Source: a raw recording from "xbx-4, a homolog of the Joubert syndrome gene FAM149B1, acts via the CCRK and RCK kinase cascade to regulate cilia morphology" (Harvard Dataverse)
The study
The authors image XBX-4, the worm homolog of the Joubert syndrome protein FAM149B1, in sensory cilia of live wild-type worms and dyf-18 mutants (DYF-18 is the worm CCRK kinase). Movies of amphid, phasmid and AWA cilia were collected to make kymographs and measure particle velocities. All recordings were deposited, including those filed as not moving or discarded, so movement should not be assumed.

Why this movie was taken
It is one of several recordings of phasmid cilia, in the tail, in the dyf-18 mutant. Grey is GFP::XBX-4, expressed from the xbx-4 promoter (promoter and tag order inferred from the file name). Dendrites and tissue autofluorescence may also appear. Single plane, one channel (488 nm), full field 512 x 512 px, 0.133 µm per pixel; 268 frames, 0.301 s apart, 0 to 80.3 s. No stimulus is recorded; age, immobilisation and body orientation are unknown. Light smoothing, fixed contrast with gamma 0.5 (brightest spots may clip), no bleach correction. Probably motion-aligned by the authors: shifting black borders and whole-image jumps or rotations can be artefacts.

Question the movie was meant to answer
How is GFP::XBX-4 distributed in phasmid cilia of a dyf-18 mutant, and do any fluorescent particles move along them, in which direction and how fast?

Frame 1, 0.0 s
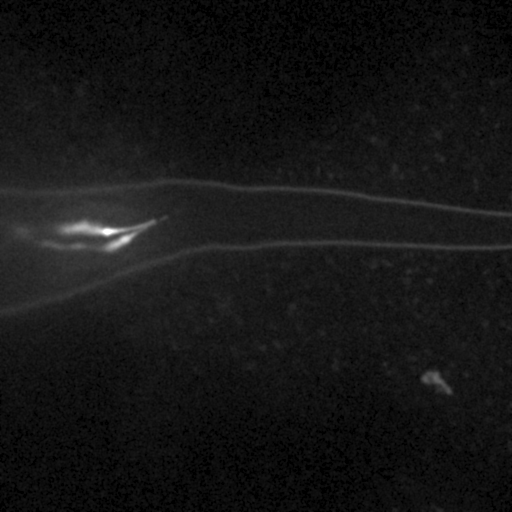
The phasmids are paired chemosensory organs in the worm's tail. In each, the PHA and PHB neurons send dendrites backward to a pore formed by glia, and each dendrite ends in a cilium. In wild-type worm cilia, kinesin-II and OSM-3 carry IFT trains tipward at about 0.75 µm/s in the middle segment and 1.2 µm/s distally, and dynein brings them back at 1.1 to 1.35 µm/s (PMC3112216); near the phasmid base kinesin-II is slower, 0.1 to 0.35 µm/s (PMC11043347). DYF-18 (CCRK) activates the MAK-like kinase DYF-5 to restrict cilium length, partly by modulating IFT (PMC9391949). The movie asks where XBX-4 sits without DYF-18, and whether it travels like IFT cargo.

Here GFP::XBX-4 enters the cilia and is also abundant around their bases. Two labelled processes, probably PHA and PHB of one side, converge toward the tapering tail spike, so the ciliary tips point posteriorly. Each has a broad swelling, probably the dendrite ending, with a compact focus at its posterior end that probably lies near the ciliary base, though only a transition-zone marker could place it. The two cilia run separately from their foci and share only the last 4 µm or so. Signal reaches about 8 µm beyond the stronger focus and 6 µm beyond the weaker one; the final 2 µm is a thin, faint piece set apart by a slight break. That could be a sparse distal segment, a separate particle or a focus effect. One frame cannot show transport.

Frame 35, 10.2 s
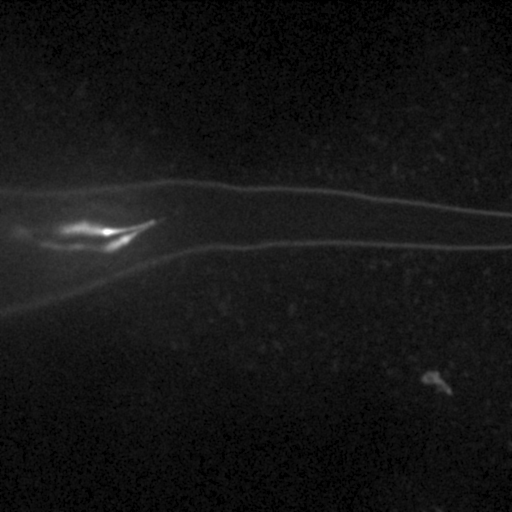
XBX-4 begins to show slow traffic along the cilia while its large basal pools stay in place. In the stronger neuron's cilium, a faint excess only about 5% above the resident signal leaves a point 2.7 µm beyond the proximal focus at about 5.5 s and reaches 3.6 µm by 10.0 s, moving tipward at roughly 0.2 µm/s. That is well below wild-type middle-segment IFT (about 0.75 µm/s, PMC3112216). Earlier, from about 2 to 6 s, one excess runs the other way along the shared bundle at about 0.6 µm/s, possibly a retrograde carrier; its neuron cannot be assigned there. These particles are too dim to pick out in single frames.

The swellings, the dendritic signal and both proximal foci keep their shape and position, so a large pool of XBX-4 remains around the ciliary bases. It dims by 10 to 15%, probably through bleaching with a small focus contribution, so molecular turnover cannot be judged from brightness.

The distal piece is already about a quarter fainter by 1.8 s and then remains a weak extension of the bundle. This slightly favours a sparse distal population over a fixed deposit, though a small focus shift or bleaching would also fit.

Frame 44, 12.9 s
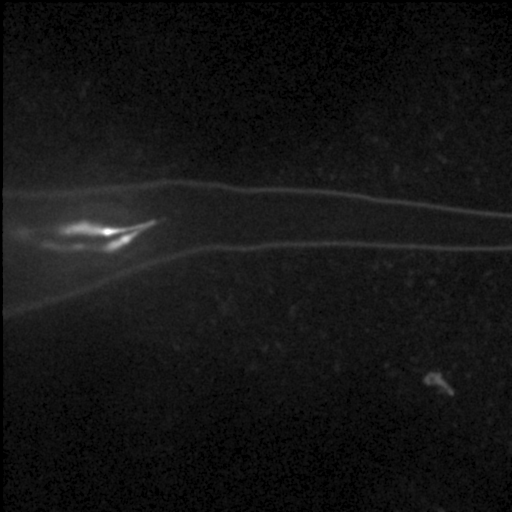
XBX-4 keeps moving slowly toward the tip of the stronger neuron's cilium. The faint excess seen at 3.6 µm from the proximal focus at 10.0 s is near 4.4 µm by about 13 s, so it has entered the shared part of the bundle at roughly 0.2 to 0.3 µm/s. A second faint excess trails it, creeping from about 1.7 µm to 2.0 µm over the same time, near 0.1 µm/s. Both are only a few per cent above the resident signal, so the single frames look still. A slow kinesin-driven train, or a train that pauses often, would move like this.

XBX-4 stays concentrated around both ciliary bases. The compact focus in the more weakly labelled neuron has been in the same place from the first frame, and its contrast with the swelling around it does not clearly change in these 2.7 s. It behaves as a retained local pool near the ciliary base, although molecules could still be exchanging through it.

The weak distal extension persists and flickers without a consistent trend, which fits a sparse distal population.

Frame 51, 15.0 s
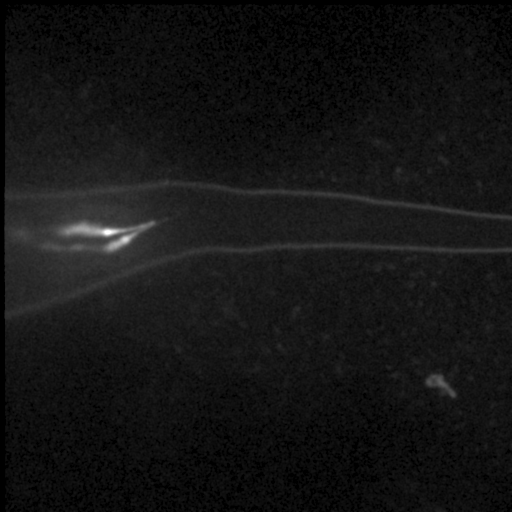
XBX-4 carries on toward the ciliary tips in two slow steps. The leading excess moves from about 4.4 µm beyond the stronger focus at 13 s to about 5 µm at 15.0 s, now close to 0.35 µm/s, faster than it went nearer the base. The trailing one moves from 2.0 to 2.4 µm, still below 0.3 µm/s. Speeding up with distance fits IFT, in which the slower kinesin-II gives way to OSM-3 along the phasmid cilium (PMC11043347), although both speeds here are low and the signal is only a few per cent above the resident pool.

The pools in the swellings and distal dendrites hold their places. The compact focus in the more weakly labelled neuron becomes about 5% more distinct from its swelling without moving, while the cuticle shifts by about 0.4 µm relative to the cilia, so a small tilt or focus change explains this best.

The thin distal extension fades at about 14.4 s. A very faint spot can be seen on the same line, over 1 µm beyond it; it was already there at the start of the recording, so it does not mark XBX-4 newly moving outward. It could be more of a thin distal segment, or something outside the cilium.

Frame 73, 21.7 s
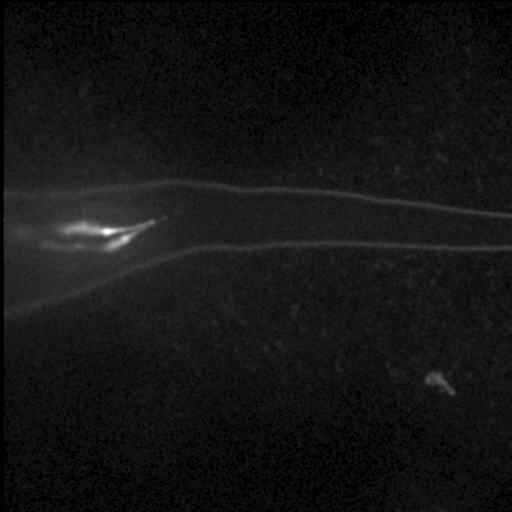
XBX-4 reaches the end of the continuous bundle as the leading particle completes its run. Its faint excess goes from about 5 µm beyond the stronger focus at 15 s to 6.1 µm at 17.5 s, about 0.45 µm/s, and is lost where the bundle drops in brightness. Over the whole visible run of 12 s it averaged about 0.3 µm/s and roughly doubled its speed distally. The trailing particle moves from 2.5 to about 3.4 µm by 21.7 s, at 0.1 to 0.2 µm/s. Slow movement near the base and faster movement farther out fits an IFT train changing motors, but slower than in wild type elsewhere (0.75 then 1.2 µm/s, PMC3112216).

XBX-4 still fills the swellings and distal dendrites. The bright focus in the stronger neuron and the compact focus in its neighbour have both held their places since the start, which supports a retained local pool near each ciliary base.

The thin distal extension keeps flickering. At 21.7 s a small spot sits near its end, about 1.5 µm beyond the bundle, and the standing fainter spot lies farther along the same line. Near-background noise or slight defocus could break up a continuous segment, so XBX-4 handed on from the bundle cannot be followed into it.

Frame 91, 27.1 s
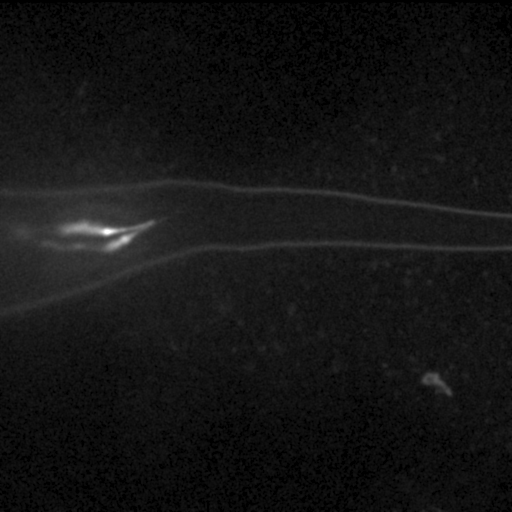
XBX-4 still moves slowly tipward in the stronger neuron's cilium. The second particle goes from about 3.5 µm beyond the focus at 22 s to 3.9 µm at 23.5 s, roughly 0.25 µm/s, after which its path is uncertain. Behind it a third faint excess appears at 2.0 µm and creeps to about 2.3 µm by 27.1 s, less than 0.1 µm/s. Particles so slow within 3 µm of the base would be expected if trains are driven by kinesin-II and pause often there, though speeds elsewhere in wild-type cilia are much higher.

Both bright foci stay where the proximal cilia begin to narrow, as they have since the start. This fits local retention, probably by binding or confinement near the base, although molecules could still exchange through them. The pools have lost about a fifth of their brightness since the start without changing shape, mostly as bleaching or slow defocus would.

In the distal cilium the spot of 21.7 s is no longer distinct by 22.6 s. A faint extension persists along the same line to about 2 µm beyond the bundle, where it has ended all along. Its constant path and end favour a thin distal segment sparsely occupied by XBX-4. Focus or noise may explain the flicker.

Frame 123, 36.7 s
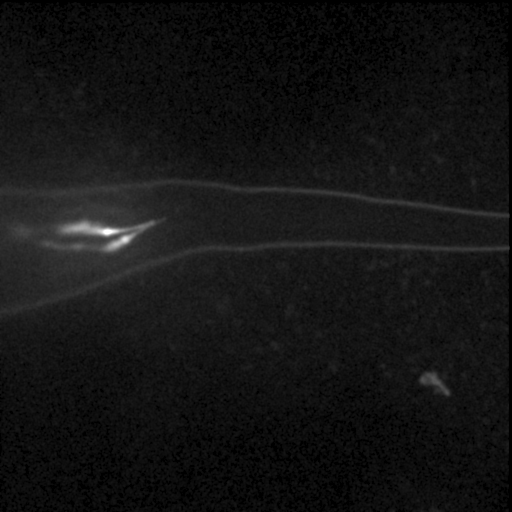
XBX-4 runs outward again before the whole ending brightens. One faint particle moves from about 3.9 µm beyond the stronger focus at 26.5 s to 5.5 µm at 32.5 s, about 0.3 µm/s; behind it, the third excess creeps from 2.3 to 2.9 µm and then stalls there until about 35 s. Two particles at different speeds in one cilium fit carriers slow near the base and faster distally.

From 34.9 to 36.7 s the swellings, foci and dendrites of both neurons brighten together by 10 to 30%, while the surrounding tail tissue does not. Both neurons gaining protein in step within two seconds is unlikely, and the dendrites also look sharper, so a focus shift or tilt of the tail is the likely cause. It partly reverses the steady dimming since the start, which must therefore include defocus as well as bleaching. Both proximal foci stay in place throughout.

The thin distal extension nearly fades by 31.9 s and returns from about 35.5 s. Because it recovers with the rest of the ending, refocusing explains the return at least as well as new delivery of XBX-4. Its end stays about 2 µm beyond the bundle, so the cilium does not visibly change length.

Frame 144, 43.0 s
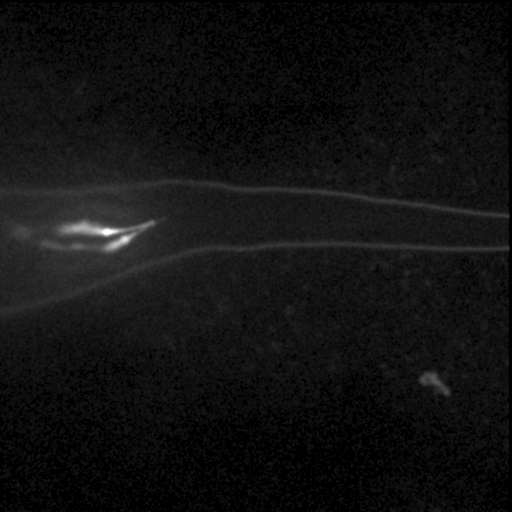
XBX-4 shows no clear directed movement in these 6.3 s. A faint excess holds at about 3.9 µm beyond the stronger focus from roughly 38 to 42 s, without advancing as the earlier particles did. It could be a paused carrier, but the ending has just come back into better focus, which disturbs comparison of small differences along the cilium, so slow traffic may simply be harder to see.

The swellings, dendrites and both proximal foci keep their shape, place and brightness; the foci have now held for the whole 43 s. This still fits local retention with possible unseen exchange.

The distal cilium holds its faint XBX-4 signal more steadily than before. The extension dims gradually after 36.7 s and ends about 2 µm beyond the bundle, on the same line. The bundle drops abruptly in brightness at the same point each time, which suggests a fixed structural boundary rather than the front of a moving train. Probably one of the overlapping cilia ends there, or a proximal region gives way to a thinner distal segment; a cilium leaving the focal plane could look similar.

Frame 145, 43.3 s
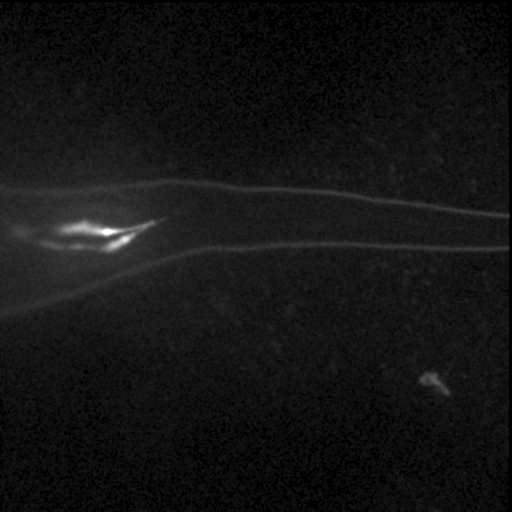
Both neurons' XBX-4 signal brightens together in this single 0.3 s step, by about 7 to 10% in the swellings and in the weaker neuron's focus. Their shapes and places do not change. Protein cannot plausibly be delivered to two dendrite endings in step this fast, so a small tilt or focus shift is the likely cause.

The background outside the worm also rises, but only because it was briefly low at 43.0 s; it returns to its usual level and cannot explain the gain in the cells.

The faint distal extension stays on its usual line beyond the abrupt drop in the bundle and looks slightly clearer. An IFT particle would advance roughly 0.15–0.45 µm in this time, so such a small change could in principle be a step toward the tip. However, no discrete spot can be matched between the two moments, and refocusing would brighten the extension as well, so the gain need not mean that more XBX-4 arrived. No direction or speed can be assigned from one step.

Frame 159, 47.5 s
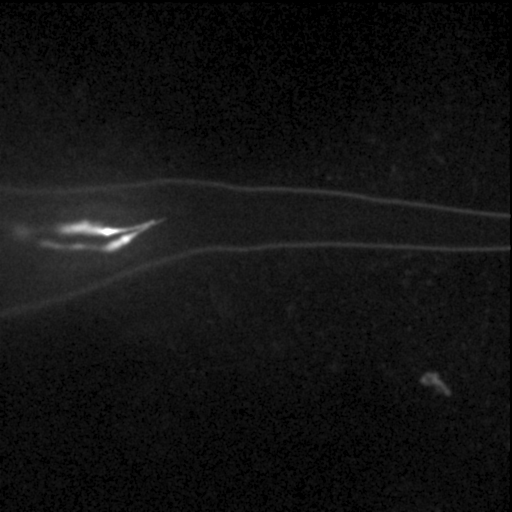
XBX-4 appears to jump in brightness across the whole ending: between 43.3 and about 44.2 s the swellings and the weaker neuron's focus gain another 20 to 30%, in both neurons at once, while the tail tissue around them stays level. The weaker dendrite sharpens too. This is best read as the tail settling into better focus, not as sudden recruitment of protein. Both proximal foci and the dendritic patch keep their places, so the patch is probably a thickening or retained pool rather than a travelling vesicle.

Tipward movement can be made out again once the ending is sharp. A faint excess goes from about 4.5 µm beyond the stronger focus at 44.5 s to 5.3 µm at 47.5 s, about 0.27 µm/s, like the earlier particles. It lies in the shared bundle, so its neuron is uncertain.

The distal extension brightens by nearly half and by 47.5 s joins the bundle more continuously, yet ends at the same place. XBX-4 thus fills an existing thin segment to varying degrees, rather than the cilium visibly growing. Better focus probably accounts for much of the gain, and delivery cannot be excluded.

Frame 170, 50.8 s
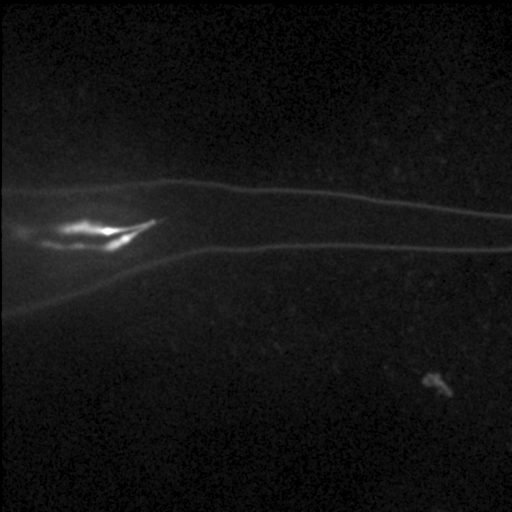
XBX-4 drains from the thin distal segment while its pools hold. The extension loses about 40% of its signal by 49 s and stays weak, whereas the swellings, foci and bundle change by only a few per cent, so a loss of focus across the whole ending does not explain it. The far end stays in the same place, which fits fewer molecules in an existing segment better than shortening of the cilium. They could have left by retrograde IFT or diffusion, but no particle is seen moving back toward the base, and the cilia shift by 0.2–0.3 µm relative to the cuticle, so a tilt of the tip alone could contribute.

In the shared bundle, a faint excess begins to move tipward, from about 4.8 µm beyond the stronger focus at 49 s to 5.1 µm by 50.5 s, near 0.2 µm/s. It is barely above the resident signal and cannot be assigned to one neuron.

Both proximal foci keep their places, as they have since the start. Persistent retention, with possible unseen exchange, remains the best reading.

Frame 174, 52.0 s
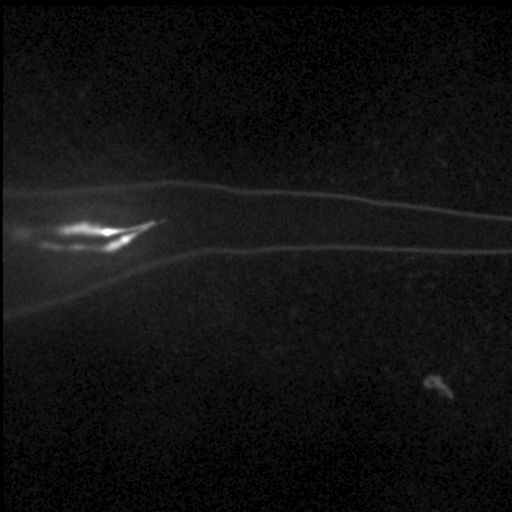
XBX-4 continues to move slowly tipward in the shared bundle. Between 50.8 and 52.0 s the faint excess advances from about 5.1 to 5.5 µm beyond the stronger focus, close to 0.3 µm/s. Such a step is only a few tenths of a micrometre and the particle is only about 5% above the resident signal, so it is easy to miss by eye even between consecutive frames.

A bright IFT particle at wild-type speeds should have moved about 0.6 to 1.8 µm in this time, and none does. What travels here is therefore dim and slow; faster trains carrying few XBX-4 molecules could still be hidden by the resident pool.

The resident pools around the ciliary bases and in the distal dendrites hold their places, as do both proximal foci and the brighter patch in the weaker neuron's dendrite.

The distal extension persists and its outer part is slightly clearer at 52.0 s, while its far end stays in the same place. XBX-4 could be gathering there in small numbers, but the change is within earlier flicker and could be a slight focus shift.

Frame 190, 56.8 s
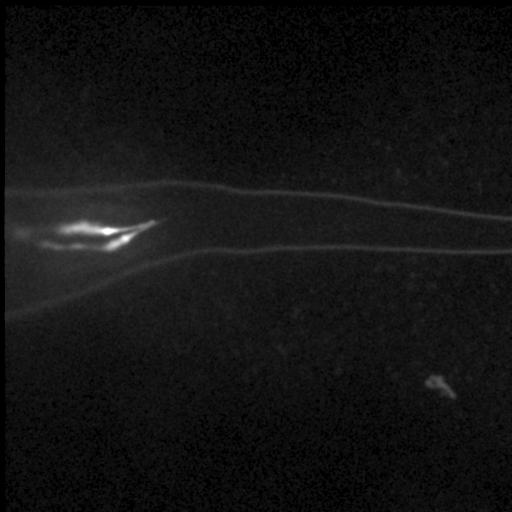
Two XBX-4 particles now travel in the same direction at once. The leading one moves from about 5.5 to 6.0 µm beyond the stronger focus by 53.5 s, about 0.35 µm/s, and is lost near the end of the bundle. A clearer one starts 1.9 µm beyond the stronger focus at 52.0 s and reaches about 2.7 µm at 56.5 s, just under 0.2 µm/s. As before, the particle nearer the base is the slower one, which fits carriers that speed up along the cilium.

XBX-4 otherwise stays mostly retained around the ciliary bases and in the distal dendrites. Both proximal foci hold their places, and the brighter patch in the weaker neuron's dendrite does not travel toward the cilium. Molecules may still be exchanging through these pools.

The thin distal segment stays on its usual line and flickers, looking fainter at 56.8 s than at 52.0 s while ending in the same place. This fits changing, sparse occupancy of an existing segment, or slight defocus, better than a change in ciliary length; no arriving particle can be followed across the drop at the bundle's end.

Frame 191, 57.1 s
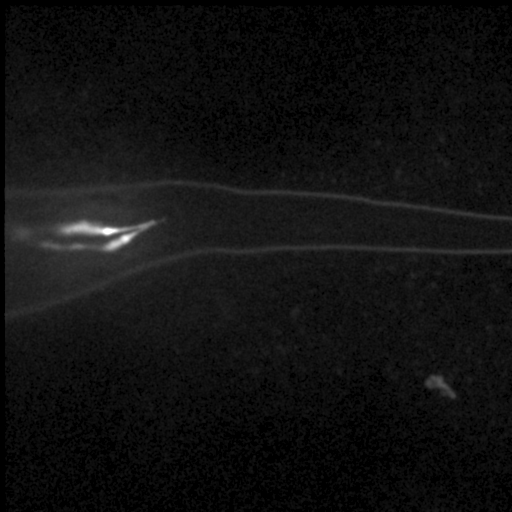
XBX-4 does not visibly redistribute in this single 0.3 s step. The pools around the ciliary bases, the distal dendrites and both proximal foci keep their shape and place, as expected if most of the protein is retained there. The slow particle near the base of the stronger cilium would advance only about 0.05 µm in this time, too little to see.

The only possible change is in the thin distal segment. Its faint, fairly even streak at 56.8 s looks slightly more spot-like toward its far end at 57.1 s, between 1 and 2 µm beyond the drop in the bundle. The background outside the worm falls by about half in this one frame, which makes so weak a signal look more contrasted. A few XBX-4 molecules may have clustered or arrived there, but no matching spot lies behind it in the previous frame, and similar spots have come and gone on this line before. It is best read as flicker in a sparse population, with no direction or speed assigned.

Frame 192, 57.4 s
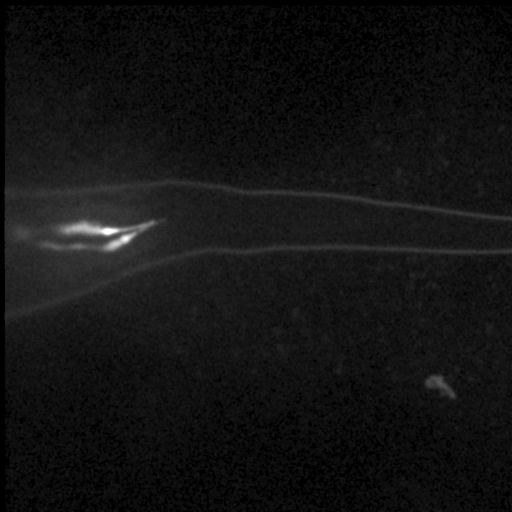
XBX-4 does not visibly redistribute in this 0.3 s step. Its pools around the ciliary bases and in the distal dendrites, and both proximal foci, keep their shape and place, as expected if most of the protein is retained there over this timescale.

In the thin distal segment, the spot-like end seen at 57.1 s now looks more like a short, even streak joined to the bundle, ending at the same place. A discrete IFT particle should have kept its form and shifted by about 0.15–0.45 µm, so the loss of the spot without a displaced partner supports reading it as flicker in a sparse population. XBX-4 could have spread along the segment by diffusion. However, the background outside the worm returns to its usual level after dipping in the previous frame, which alone would fill a faint gap, and the tail does not measurably move relative to the cilia. No direction or speed can be assigned from this step.

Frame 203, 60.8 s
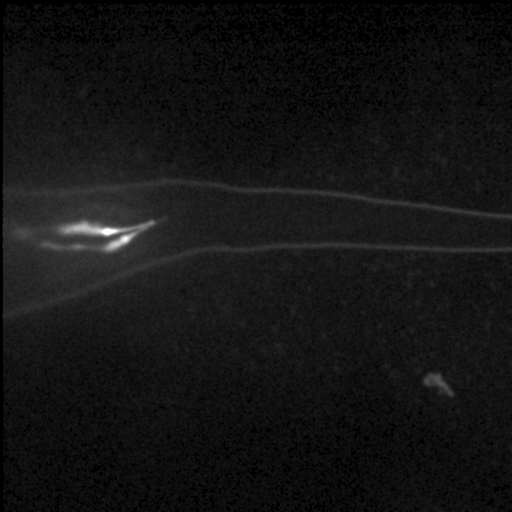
An XBX-4 particle slows to a stop in the proximal part of the stronger neuron's cilium. The excess that had reached about 2.7 µm beyond the focus at 56.5 s is at 2.9 µm by 58 s and stays there through 60.8 s. Another excess stalled at the same distance earlier, near 32 to 35 s, so carriers may pause at a preferred place, possibly where motors change or the axoneme alters; two pauses are too few to be sure.

XBX-4 remains retained around the ciliary bases and in the distal dendrites. Both proximal foci hold their places, and the brighter patch in the weaker neuron's dendrite does not advance toward the cilium. Stable binding or confinement could maintain these pools, as could balanced exchange.

The thin distal segment brightens briefly at about 58 s and then falls back to its level of 57.4 s, with its far end in the same place. Sparse, fluctuating occupancy fits this better than any change in ciliary length. The cuticle shifts by 0.3 to 0.4 µm relative to the cilia, so slight defocus could also alter the segment.

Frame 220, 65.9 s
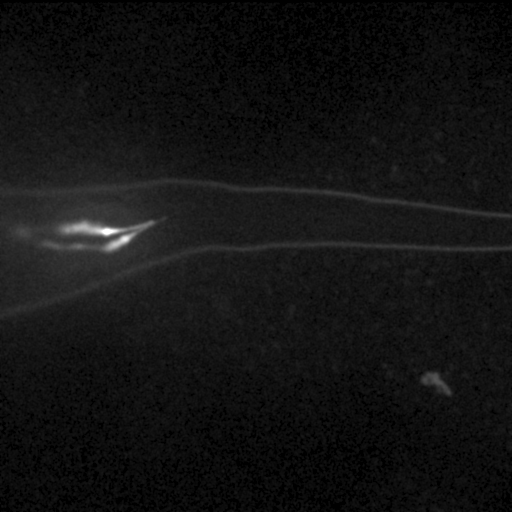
XBX-4 moves little along the cilia over these 5.1 s. The excess that paused 2.9 µm beyond the stronger focus is near 3.1 µm at 62.5 s; a faint signal at 4.4 µm from 64 s could be the same particle moving on, but the link between them is not secure.

The pools stay largely in place around the ciliary bases and in the distal dendrites. Both proximal foci hold, as they have since the start, and the patch in the weaker neuron's dendrite has not moved toward the cilium. The pools dim by roughly 5 to 10% together, as bleaching or slow defocus would produce, rather than XBX-4 leaving any one place. The cuticle shifts by about 0.2 µm relative to the cilia, so a small tilt may add to this.

The thin distal segment keeps its faint signal on the same line, flickering mildly and looking slightly clearer by 65.9 s than at 60.8 s. Its far end stays in the same place. Sparse, fluctuating occupancy still fits, whether IFT or diffusion supplies it.

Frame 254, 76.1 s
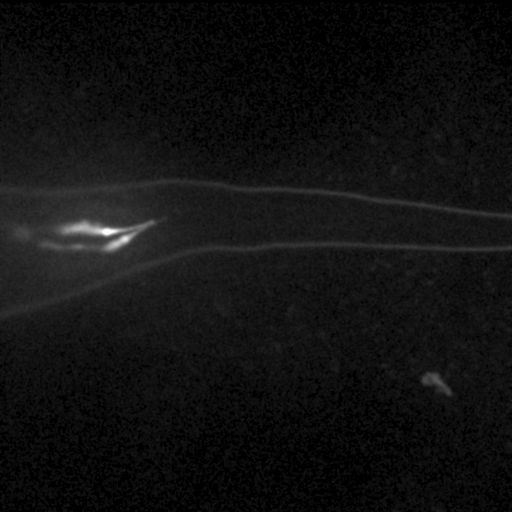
XBX-4 remains held around the ciliary bases and in the distal dendrites over these 10.2 s, with no net redistribution, but its brightness is not constant. The swellings and the weaker focus fade by roughly 10 to 15% until about 73 s, then both neurons brighten together by about 10% within half a second. The surrounding tissue does not change, so the tail has probably come back into focus, as in the larger steps near 36 and 44 s. With bleaching and refocusing both acting, brightness cannot show whether these pools exchange molecules. Their fixed places still suggest retention by binding or confinement, or balanced exchange.

Any tipward traffic is now weak. A faint excess may creep from 1.9 to 2.7 µm beyond the stronger focus between about 70 and 76 s, near 0.13 µm/s, but slow outward movement no longer stands out over movement in the other direction. Bleaching leaves less signal to see it with.

The thin distal segment fluctuates: it is faint at about 71–72 s and visible again from about 73.5 s, with the refocusing, and its end is in the same place. This again fits sparse, variable occupancy, or slight defocus, rather than a change in ciliary length.

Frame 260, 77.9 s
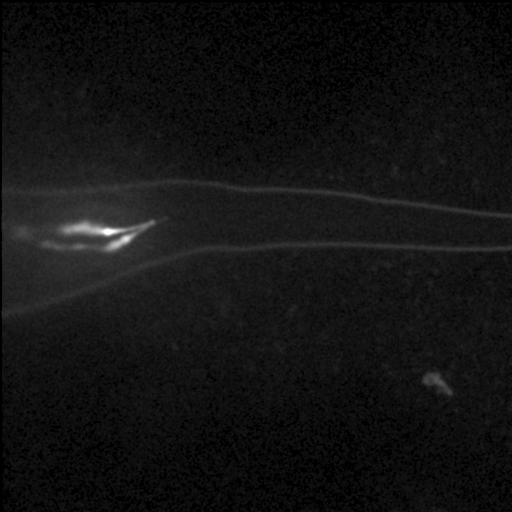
XBX-4 stays held around the ciliary bases and in the distal dendrites, with no visible redistribution over these 1.8 s. Both proximal foci keep their places, as they have since the start, and the patch in the weaker neuron's dendrite does not travel.

A bright IFT particle at wild-type speeds would have covered about 0.9 to 2.7 µm in steps short enough to follow, and none does along either cilium or the shared bundle. The slow, dim particles of earlier intervals are not evident here either, though at 0.1 to 0.3 µm/s they would move only a few tenths of a micrometre in this time. Bleaching has also left less signal to see them by, and molecules could still exchange by diffusion.

The thin distal segment flickers on its usual line: it looks more spot-like near its end at about 77.0 s, then is a faint streak again by 77.9 s, ending in the same place. No displaced spot links these moments, so sparse, fluctuating occupancy or slight defocus fits better than a particle reaching the tip.

